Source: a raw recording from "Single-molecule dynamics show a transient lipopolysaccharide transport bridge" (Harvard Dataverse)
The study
The authors film bacteria (inferred to be live Escherichia coli) by TIRF microscopy, with one subunit of the machine (LptA, B, C, D or E) dye-labelled per strain. These proteins carry LPS from the inner to the outer membrane. Recordings at 0.1 s per frame are for tracking; slower ones are for spot lifetimes.

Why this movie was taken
It is one of several recordings of cells carrying an arabinose-inducible LptC-LptA fusion protein, with uninduced controls. Here the file name indicates arabinose induction (concentration unknown). Grey spots: labelled LptB, the cytoplasmic ATPase of the inner-membrane complex; its identity is inferred from strain numbers, and tag and dye are unknown. Cell outlines are not shown. Only the cell side next to the coverslip is lit. 150 frames, 0.10 s apart, 0 to 15.2 s, the start of a 41 s recording; no stimulus during the movie. Spot-rich 30.7 µm crop, 0.080 µm per pixel, lightly smoothed, static background subtracted, fixed contrast, no bleach or drift correction. Spots may also vanish by bleaching, blinking or leaving the lit zone; some may be dye on the glass. Brightness and counts are not comparable between movies.

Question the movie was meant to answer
How do individual LptB spots behave over time, in position and visibility, when the fusion is induced?

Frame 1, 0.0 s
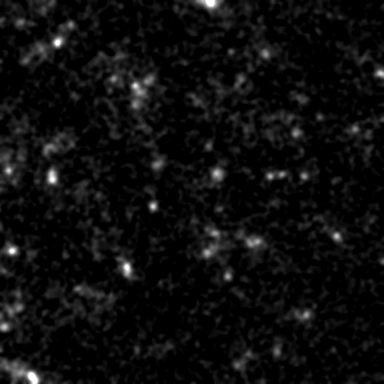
Each bacterium builds LPS at its inner membrane and must move it across the periplasm to the outer surface. From other work, two LptB ATPases sit on the cytoplasmic side of LptF and LptG, and their ATP hydrolysis drives LPS from the inner membrane onto LptC, then along LptA to LptD and LptE in the outer membrane. A complete bridge ties the inner-membrane complex to an outer membrane whose proteins barely move, and in another trans-envelope system such a tie does slow the inner-membrane partner (TolA, held by a colicin; PMC5852019). Bridged LptB should therefore be nearly stationary, whereas unbridged LptB should wander within the fluid inner membrane. The induced LptC-LptA fusion joins two bridge parts covalently, and the movie can probe whether LptB stays put, and for how long, under that condition.

At the start, labelled LptB appears as a few dozen compact spots, isolated or in pairs and small clusters, over fainter hazy patches. A sharp spot within a 0.1 s frame suggests a molecule that moved little during the exposure; the haze is probably faster or out-of-focus LptB, or cell autofluorescence. A spot can be bright because one complex carries two LptB copies, but these lie only nanometres apart, so an elongated spot needs two neighbouring complexes. One frame cannot separate bridged complexes from slow free ones or from dye stuck on glass.

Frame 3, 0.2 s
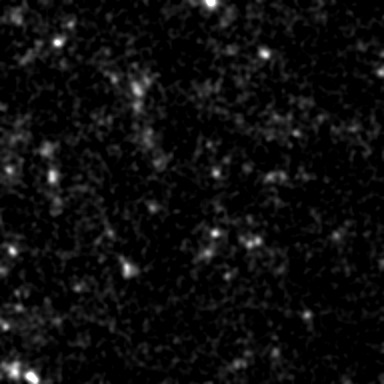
Much of the visible LptB stays in place over these 0.2 s: most bright spots, isolated or paired, return in all three frames within about a tenth of a micrometre. This fits LptB held in bridges, but also a large free complex: at the 0.02 to 0.07 µm²/s measured for mannitol permease, another multi-pass E. coli inner-membrane protein (PMC5627921), it would move only about 0.1 to 0.25 µm in this time. Dye on the glass would look the same. The dim, diffuse patches rearrange from frame to frame, as expected if a faster, unbridged pool exists, though noise contributes.

One elongated spot briefly resolves into two peaks roughly half a micrometre apart, suggesting two separate complexes, since the two LptB copies of one complex lie too close together to be resolved. A few spots dim and one brightens without moving, which could be blinking or small changes in depth; so far, nothing shows LptB binding or leaving a bridge.

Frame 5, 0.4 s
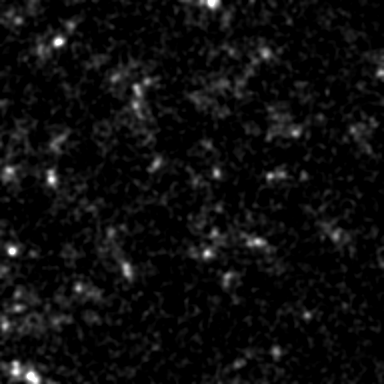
Most visible LptB is still held in place: through 0.4 s, the isolated spots and the cluster of about four spots keep their positions to within roughly a tenth of a micrometre. Each added frame makes free membrane diffusion somewhat less likely for these spots, but bridged complexes and dye on the glass still look alike. The elongated spot just below the hazy patch shows two peaks about half a micrometre apart at both 0.3 and 0.4 s, which supports two separate complexes.

The hazy patch is rod-shaped and nearly 3 µm long, the footprint expected of one cell, and its brightest part changes from frame to frame by up to 1.6 µm. No complex embedded in the membrane could move that far in 0.1 s. Many molecules sharing the cell's footprint, with different ones bright in turn, or noise on a dim steady glow, explains this more simply than one fast molecule; LptB free in the cytoplasm remains possible.

Some spots fade in place, and one faint spot is lost by 0.4 s. Another sharpens where it sits, possibly LptB slowing down or being captured, but this is within the flicker seen so far.

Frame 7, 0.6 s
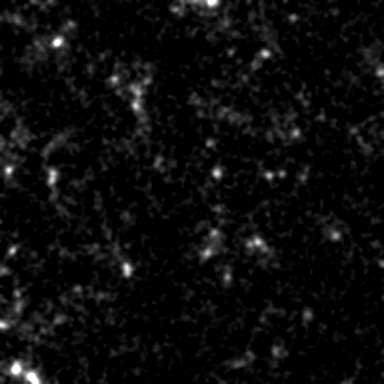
Most trackable LptB remains held. The isolated spots and the side-by-side pair, about 1 µm apart, are still within roughly a tenth of a micrometre of their 0.4 s positions. A free complex diffusing at the rate assumed earlier would probably have wandered 0.2 to 0.35 µm since the start, so bridging becomes somewhat more likely for these spots, although dye on the glass would also stay put.

The spot with two peaks below the hazy streak keeps both about 0.6 µm apart, but their relative brightness shifts from lopsided toward equal. This suggests two anchored complexes whose dyes fluctuate independently.

The streak above it stretches into a faint arc. This may be mobile LptB spread along a cell's edge during one exposure, or just noise joining weak emitters.

Elsewhere, one spot fades in place after 0.4 s and another, near the cell margin, is clearly dimmer only at 0.6 s. Blinking or bleaching explains both as well as release from a bridge does.

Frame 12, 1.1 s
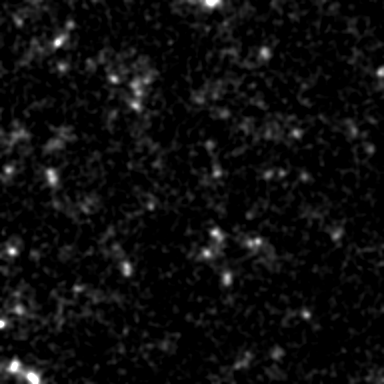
LptB spots begin to appear and settle in this interval. About 2 µm from a bright spot that holds its place, a new one is faint at 0.7 s, clear by 0.8 to 0.9 s, and still at the same site at 1.1 s. This is what a mobile complex captured into a bridge would look like, but no approach is visible, so a dye recovering from a dark state or a molecule entering the lit zone fits equally well. A spot beside the central pair also brightens from 0.9 s without moving, favouring a change in dye or depth, or a second arrival.

Most older spots, including the side-by-side pair and the cluster, remain within about a tenth of a micrometre. Free complexes at the rate assumed earlier would probably have wandered 0.25 to 0.5 µm since the start, so anchoring gains support, though glass-bound dye remains possible. One isolated spot dims in place without a visible departure.

The faint arc is gone by 0.7 s, but haze still fills the same rod-shaped patch: the arc was a passing fluctuation, while the patch behaves as one cell's steady glow, from mobile LptB or autofluorescence.

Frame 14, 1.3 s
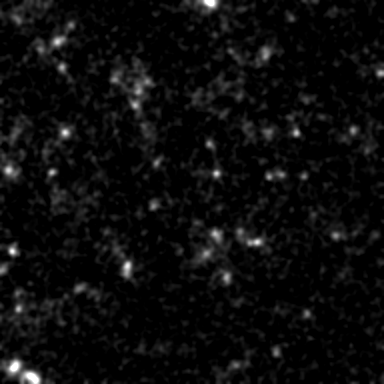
LptB loses one fluorescent neighbour and may gain another. In the two-peak spot below the haze, the lower emitter disappears between 1.1 and 1.2 s, while the upper one stays in place through 1.3 s. Losing one peak within a single frame supports two independent emitters. Bleaching, blinking or release from a bridge could each cause it, and no departing molecule is seen.

Where there was only diffuse signal at 1.1 and 1.2 s, a compact LptB spot appears at 1.3 s. A mobile complex that has slowed or been captured would look like this, but so would a dye recovering from a dark state, and one frame cannot show that it stays. It is nearly 4 µm from the lost emitter, too far for a membrane complex to have diffused in 0.2 s.

One isolated spot to the right creeps roughly 0.25 µm, perhaps an unbridged complex, though localisation error contributes. The side-by-side pair remains in place, as bridged or glass-bound molecules would.

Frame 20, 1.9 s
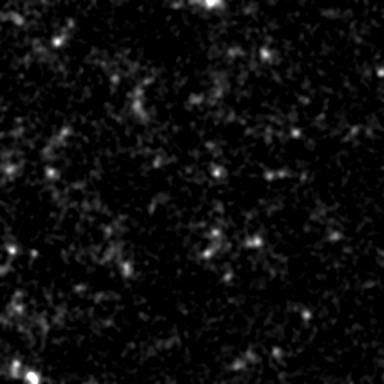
LptB stays lit at the site that appeared at 1.3 s, at one end of what is probably a single cell. The rest of that cell carries a haze nearly 3 µm long that was already there before the site lit up. A narrow streak along it at 1.4 s, fading through 1.6 s and weaker at 1.8 and 1.9 s, is a brightening of this steady glow, so it shows neither an arrival nor a departing molecule. The glow could be many mobile LptB molecules sharing the cell's footprint, or autofluorescence. It fills the cell evenly, so it does not look like a row of bridges.

Near the central pair, a weak LptB neighbour disappears between 1.3 and 1.4 s and stays absent, through bleaching, a long dark state or release. By contrast, one of the brightest spots nearly vanishes around 1.7 s, then partly recovers in place, so a brief loss need not mean a broken bridge. Most other spots stay put, still bridged or glass-bound.

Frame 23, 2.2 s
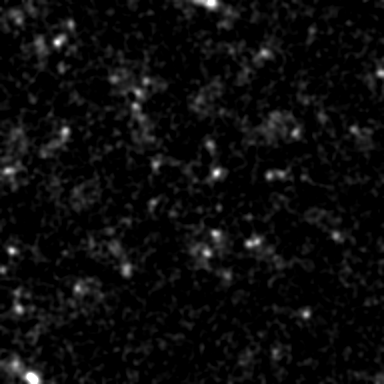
Three LptB emitters hold fixed places along what is probably one cell, about 1.1 µm apart. They have been lit since the start and keep their positions to within about a tenth of a micrometre; at 1.9 s they merely blend into a curved streak before separating again at 2.0 s. This fits several bridged complexes, although dye on the glass could also stay put. Below them a faint haze runs on along the cell with a changing shape, as a mobile pool or noise on a dim cell glow would. Beside another held spot, haze about 2 µm long persists through 2.2 s, again the glow of a cell and too lasting to be a single passing molecule.

Below that haze, a bright LptB spot weakens at 2.0 s, is barely visible at 2.1 s and is gone at 2.2 s, without visibly leaving. Its graded loss could reflect bleaching of more than one dye, drift out of the lit zone, or release from a bridge followed by faster motion. Most other spots remain held.

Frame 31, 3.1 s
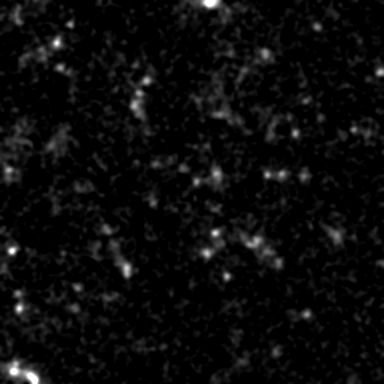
LptB emitters come and go at fixed sites while most of the population stays held. About 1.8 µm from the bright central spot, one becomes visible at 2.5 s and flickers in place through 3.1 s, which favours a fluctuating dye over capture. The emitter above the central spot dims to about half from 3.0 s without moving, a change in dye or depth and not a departure. In the probable cell running off to the right of the central cluster, a new LptB emitter is compact from 2.9 s and keeps its place, as capture or dye recovery would look; no approach is seen.

Two emitters are lost. On the left, the held LptB beside the 2 µm haze is distinct through 2.8 s and replaced by haze at 3.1 s. About 2 µm from the row of three emitters, another goes dark at 3.0 s after holding its site since the start. Release is possible for both, but bleaching explains them equally well.

The three emitters in the probable single cell, and the side-by-side pair, stay put. Free complexes would probably have wandered 0.5 to 0.9 µm since the start, so bridging or dye on the glass remains likelier.

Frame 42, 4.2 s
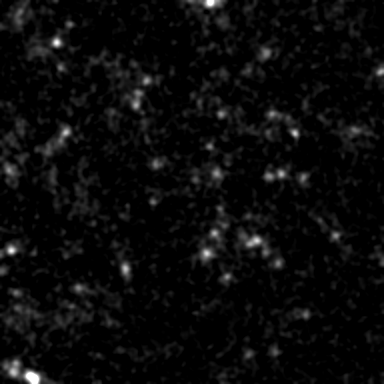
LptB keeps its places along the probable single cell, and faint signal fluctuates between the anchors. The haze below the three fixed emitters forms a thin line 4 to 5 µm long at about 3.5 s, ending near another emitter, and is patchy by 4.2 s. Faint signal has lain along this path on average since the start, and its bright patches change independently along the cell and from one frame to the next, so the line is probably a chance alignment on a steady cell glow. Mobile LptB or autofluorescence could supply that glow; no membrane complex could cover the length in 0.1 s.

The emitter 1.8 µm from the central spot fades by 3.6 s and is only faint at 4.2 s, weakening the idea of lasting capture. The LptB that lit up at 2.9 s to the right of the cluster stays within about a tenth of a micrometre, which for 1.3 s is stiller than free diffusion predicts. On the left, where LptB gave way to haze at 3.1 s, a compact spot is present from 3.7 s. Blinking, a change in depth or a new arrival would fit, so that loss need not have been release. Most other spots, including the side-by-side pair, stay put.

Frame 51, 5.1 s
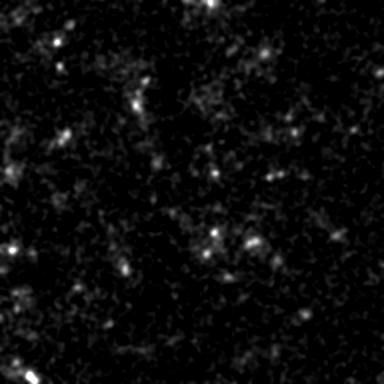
One LptB emitter that had been held now begins to wander. To the right of the central cluster, the molecule that lit up at 2.9 s keeps its place to within about a tenth of a micrometre until 4.6 s, then sits nearly half a micrometre further along its probable cell by 4.9 s. A complex released from a bridge into the inner membrane would behave like this, and dye fixed to the glass would not; two molecules, one darkening as another lights up, could imitate it.

In the probable single cell, the haze again looks like a thin line, nearly 5 µm long, at 4.8 s and is patchy at 4.9 s while both end emitters remain. Such alignments are no commoner than independent flicker of a dim cell glow would give, so this needs no burst of mobile LptB.

Below the farther emitter, an isolated LptB spot drops abruptly to about half at 4.8 s and stays there through 5.1 s without moving, as if one of two dyes went dark. About 1.9 µm from it, another emitter becomes visible by 5.0 s. The central spot and side-by-side pair remain held, still bridged or glass-bound.

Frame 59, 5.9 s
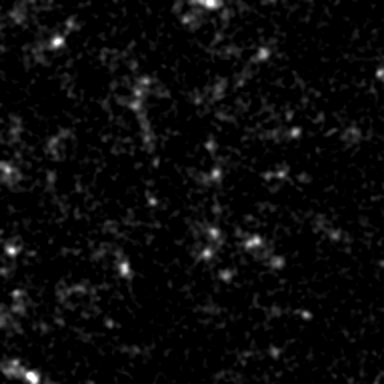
The wandering LptB to the right of the central cluster stays displaced, moving within about 0.3 µm until 5.5 s and then heading back along its probable cell by 5.8 s. Reversal without leaving the cell fits slow membrane diffusion of an unbridged complex better than directed movement.

On the left, a bright double LptB spot weakens from 5.4 s, becomes diffuse by 5.6 s and leaves only haze by 5.9 s. To the upper left, the emitter that appeared at 0.8 s goes dark at 5.7 s after holding its site for nearly 5 s. Stepwise bleaching or release could explain either; no departure is seen. Between the probable single cell and the central spots, one of two emitters about 1.9 µm apart dims sharply after 5.6 s while its partner stays, as independent dyes would.

Below the three fixed emitters, the haze looks like a narrow tail about 3 µm long from 5.6 to 5.9 s, within the fluctuations of that cell's steady glow. Most others hold, where free complexes would probably have wandered 0.7 to 1.3 µm since the start.

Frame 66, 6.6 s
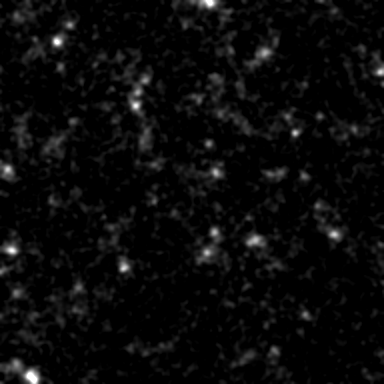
The wandering LptB to the right of the central cluster travels on and is then lost. It reaches the far end of its probable cell by 6.4 s, about 0.75 µm from its turning point at 5.2 s, and goes dark by 6.6 s. This is the clearest mobile emitter so far, and its pace suits a slow, unbridged membrane complex; bleaching or leaving the lit zone could end its track.

The three emitters in the probable single cell and the emitter farther along it stay lit and in place, while the haze between them changes from patchy to wide to a separate patch by 6.6 s, like a dim cell glow with noise. The brightest elongated spot on the left shifts by about a quarter of a micrometre along its length around this time, as slow motion or the loss of one of two close emitters would look.

About 6 µm from the bright double spot near the centre, an emitter dims for one frame at 6.4 s and is back at full strength by 6.6 s, so a brief blink is enough. About 2.4 µm from the lower central spot, an emitter held since the start is lost at 6.3 s without visible departure, through bleaching, a dark state or release.

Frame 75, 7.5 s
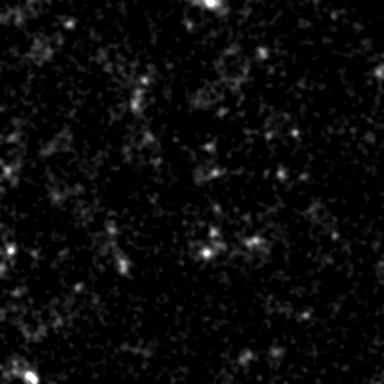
Several long-held LptB emitters change within a fraction of a second of each other. To the upper left, one of the brightest is lost at about 6.8 s, while its neighbour 1.7 µm away remains. At nearly the same moment the left member of the side-by-side pair goes dark, leaving only weak flicker about a quarter of a micrometre from its place, while its partner 1 µm away is unaffected. Each had held its site since the start. With neighbours steady, a shift in focus is unlikely; bleaching, a dark state or release are all possible.

Other sites gain signal. About 2.5 µm from the brightest upper spot, a new emitter appears by 7.1 s and holds its place through 7.5 s. About 3 µm from the bright elongated spot, another is clear by 7.3 s. The lower central spot steps up by nearly half from 7.2 s without moving, as a second dye or second complex lighting up at one site would look. No approach is seen, so capture and dye recovery remain equal.

In the probable single cell the haze looks like a line again at 6.9 s and is patchy by 7.1 s, while the emitter at its far end stays lit throughout.

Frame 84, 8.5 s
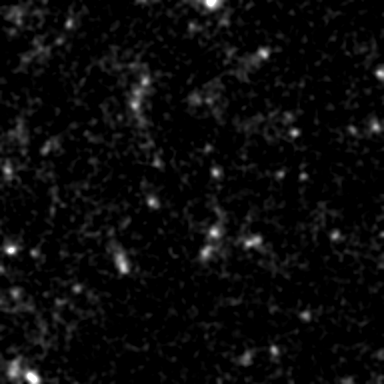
LptB lights up again at a site it has used before. About 3 µm beyond the farther emitter of the probable single cell, a spot that was visible at the start and for much of the movie, then dim from about 7.2 s, is back at 7.7 s and brighter than before, staying within about 0.2 µm through 8.5 s. Repeated return to one place fits a fluctuating dye on a held complex, or on the glass, better than capture of a new complex; re-occupation of a favoured site cannot be excluded. Near the right margin, another LptB emitter is compact from 8.3 s.

The emitter about 3 µm from the bright elongated spot, clear from 7.3 s, fades by 8.0 to 8.2 s. Bleaching, blinking or release could explain that loss. In the probable single cell, faint signal between the anchors flickers at 7.8, 8.0 and 8.4 s as before, within the noise of its dim glow. The two central spots stay put but swap in brightness, as independent dyes would.

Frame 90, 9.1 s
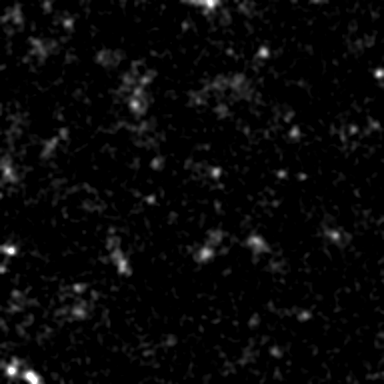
One of the two central LptB emitters is lost. The upper one is still clear at 8.7 s, then only haze remains from 8.8 through 9.1 s, while its partner about 1.7 µm away stays put. Loss within one frame after holding its site since the start suggests a single dye bleaching, entering a dark state or being released from a bridge; no departing molecule is seen, so these remain unresolved.

To the lower left, a new LptB spot appears abruptly at 8.9 s about 2 µm from a held one and stays near that site through 9.1 s, too briefly to call captured. The emitter beyond the probable single cell, which relit at 7.7 s, still sits within about 0.2 µm of that place.

Beside the held upper-right spot, haze forms a broad band roughly 6 µm long for one frame at 9.0 s. It covers two patches that glow faintly throughout, probably two or more neighbouring cells, so it need not be one mobile pool; the held spot does not move.

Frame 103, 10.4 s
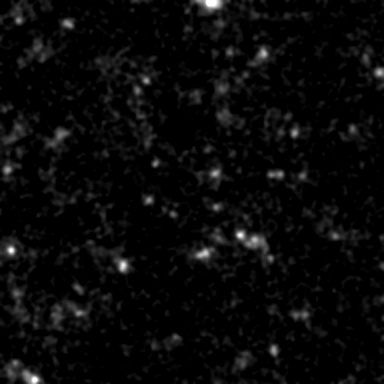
The probable single cell loses one of its three fixed LptB emitters. The lowest is clear through 9.8 s but only haze remains at 10.0 s, and by 10.4 s just the upper two are visible. This weakens its role as a lasting anchor, although bleaching or a dark state fits as well as release from a bridge. Faint signal still runs toward the farther emitter, so the cell's glow did not come from that emitter.

Near the centre, LptB appears about 1.3 µm from the elongated spot, faint at 9.8 s, clear at 10.2 s and bright at 10.4 s. Capture is possible, but in-place brightening without a visible approach favours dye recovery or a depth change. To the right of this cluster, in the probable cell where an emitter wandered and was lost by 6.6 s, LptB is visible again from about 10 s. On the left, an emitter is bright at 9.8 s near one end of the 3 µm haze, where others have lit up before.

At the lower left, one of a bright pair gives way to haze between 9.5 and 9.8 s while its partner stays, and a spot at the left margin also goes dark by 9.7 s, as independent emitters would.

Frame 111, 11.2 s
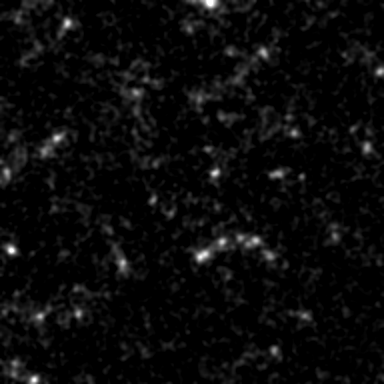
LptB now occupies a gap between held emitters, apparently along one long cell or two end to end. Near the centre, only haze lies between two bright groups at 10.4 s. A spot appears there at 10.5 s, is compact by 10.7 s and keeps its place to within about a tenth of a micrometre through 11.2 s, completing an arc about 6 µm long. Haze condensing into a still spot is what capture into a bridge would look like, but no approach is seen and a recovering dye fits too. The neighbour that brightened by 10.4 s dims but stays. Near the right margin, another LptB emitter becomes visible at 10.6 s and holds.

Two emitters do move. In the 3 µm cell on the left, LptB lies nearly half a micrometre further along the cell at 11.2 s than at 9.8 s, having flickered between. In the cell at the right flank of the arc, an emitter shifts about a third of a micrometre toward the arc by 11.2 s. Both stay within one probable cell, as unbridged complexes in the membrane would, although successive molecules lighting up could imitate motion. The emitter beyond the probable single cell shifts by 0.2 to 0.3 µm near 10.7 s, so it too may be only loosely held.

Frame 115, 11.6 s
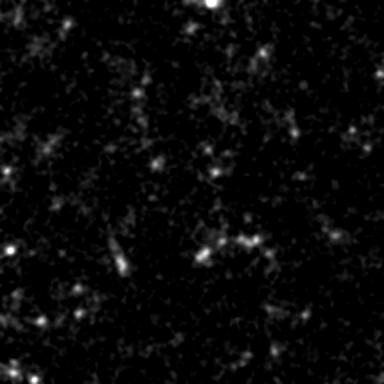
Both emitters left at the side-by-side pair's sites go dark together at about 11.5 s, the steady right one and the weak one 1 µm to its left, while a third spot in the same row stays lit. One focus change is therefore unlikely; chance bleaching, or two LptB molecules on one structure leaving the lit zone, would fit.

At the lower left, a new LptB emitter appears at 11.1 to 11.2 s and shifts about 0.3 µm by 11.6 s, brightening as it goes. This is a short visible movement of newly seen LptB, as a slow membrane complex would make, but not yet a capture. The emitter beyond the probable single cell is lost at 11.4 s.

To the upper left, the mobile LptB in the 3 µm cell is bright through 11.4 s, gives way to a blur farther along the cell at 11.5 s, then to haze. Faster motion during the exposure or bleaching both fit. Left of the central arc, the held spot lengthens at 11.5 to 11.6 s into a narrow tail over that cell's standing glow. Its bright end barely moves, so this is not a complex leaving; a second emitter close by is simplest. The arc's emitters stay put, still bridged or glass-bound.

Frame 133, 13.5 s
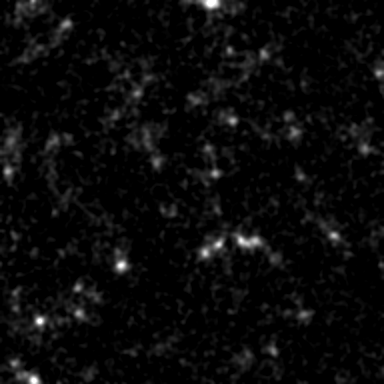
A long-held LptB emitter is lost abruptly. Near the left margin, a bright isolated spot keeps its position to within about a tenth of a micrometre through 12.9 s, then falls to nothing by 13.1 s and stays absent at 13.5 s. It is about twice as bright as most spots, so it may carry more than one dye; losing all of it within 0.2 s would then suggest release or leaving the lit zone, whereas a single bright dye could simply bleach. It could also sit on the glass, and no departing molecule is seen.

The lower-left LptB that appeared and moved at 11.1 to 11.7 s has settled. It dims at 11.9 and 12.2 s, doubles in brightness by 12.7 s and then stays within about a tenth of a micrometre. Motion followed by arrest is what capture into a bridge would look like, but the step in brightness means a second dye or complex at the site fits too.

In the arc, the emitter in the former gap is replaced near 12.0 s by one about half a micrometre away, by a short move or a change of molecule. Another emitter, left of the upper right-hand spots, lights up at 11.8 s and holds. In the probable single cell the uppermost fixed emitter fades by 13.2 s. Left of the arc, the spot's bright extension at 12.5 to 12.9 s has gone by 13.5 s while its end barely moves.

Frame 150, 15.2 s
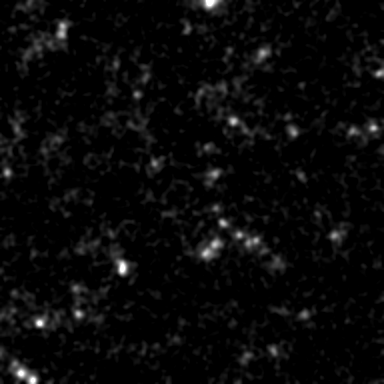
One LptB emitter goes dark while another lights up about 1.8 µm away near the right margin. The second is faint at 14.7 s and clear at 14.8 s, when the first is still visible; the first is gone by 14.9 s. Seen together, they must be separate molecules, not one hopping between bridges, and the second site had already been lit at 8.3 s.

LptB also moves slowly within a cell. In the probable cell reaching up and left from the held lower-right spot, an emitter travels about 0.7 µm along the cell between 13.5 and 14.9 s, flickering, while the held spot 3 µm away does not move. An unbridged membrane complex would do this; dye on glass would not. In the arc, LptB becomes sharp about 1.6 µm from its nearest neighbours only in the last frame, too late to judge.

Many spots still hold their sites. Beyond a shared drift of about 0.17 µm in 15 s, the steadiest show almost no growth in displacement over 5 s, a diffusion coefficient of about 0.0001 µm²/s or less, against 0.02 to 0.07 for a free multi-pass protein (mannitol permease, PMC5627921). Slow free diffusion is thus excluded for them; bridging and glass-bound dye remain unseparated.

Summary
From other work, LptB ATPases beneath LptF and LptG power LPS transfer onto LptC and along LptA to the outer membrane. A complete bridge should hold LptB nearly still; unbridged complexes should wander in the inner membrane. Here, about two dozen LptB sites stayed lit in place for almost the whole 15.2 s. Others went dark without travelling: an upper-left spot and the left member of the side-by-side pair at 6.8 s, one of two central emitters at 8.8 s, the rest of the pair at 11.5 s, and a left-margin spot at 13.0 s. New spots appeared and stayed, as near the centre from 10.5 s, and some sites relit after dark periods, as at 7.7 s, so loss did not always mean departure. A minority moved. To the right of the central cluster, one emitter held from 2.9 to 4.6 s, then wandered up to 0.75 µm until it was lost by 6.6 s; others shifted 0.3 to 0.75 µm within a probable cell at 9.8 to 11.4, 11.2 to 11.7 and 13.5 to 14.9 s. The diffuse signal filled cell-shaped patches throughout; its apparent lines, as at 4.8 s, were no commoner than chance flicker would give.

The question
Partly. For position, most trackable LptB is stationary: about two thirds of tracks lasting 2 s or more stayed within 0.3 µm after correcting a shared drift of 0.17 µm, and the steadiest had diffusion coefficients of about 0.0001 µm²/s or less, far below the 0.02 to 0.07 of a free multi-pass membrane protein (PMC5627921). For visibility, LptB ranged from briefly seen to persistent, and sites lit at one time fell only from 48 to 41. These are not bridge lifetimes, because bleaching, blinking and depth changes look the same. Stillness is not specific to induction: in one uninduced recording, a similar share of tracks stayed put. Glass-bound dye also contributes somewhere: in a sister induced recording with outlines, most persistent spots lie on or beside cells, but a few lie clearly off them. One recording per condition cannot show an effect of the fusion.

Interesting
First, LptB held for 1.7 s and then wandered (2.9 to 6.6 s), and another emitter moved about 0.3 µm and then settled (11.1 to 12.7 s). These are the movie's best candidates for release from and capture into a bridge. I am moderately confident of the motion and much less sure that each was one molecule, because successive dyes can imitate it. Sparser labelling and two-colour imaging with LptD would test it.

Second, a faint glow filled whole cell footprints. In the sister recording it marks some outlined cells and not others, which argues against autofluorescence shared equally by all cells and fits a mobile LptB pool that varies between cells, although uneven contact with the glass could also do this. Millisecond exposures, unlabelled cells, and an LptB mutant unable to bind LptF and LptG would separate these.

Third, several held sites lay in rows, including three about 1.1 µm apart in one probable cell and an arc near the centre. Bridges might favour certain envelope regions, but chance is quite possible. Mapping sites onto many outlined cells, with labelled LptD, would test for preferred positions.

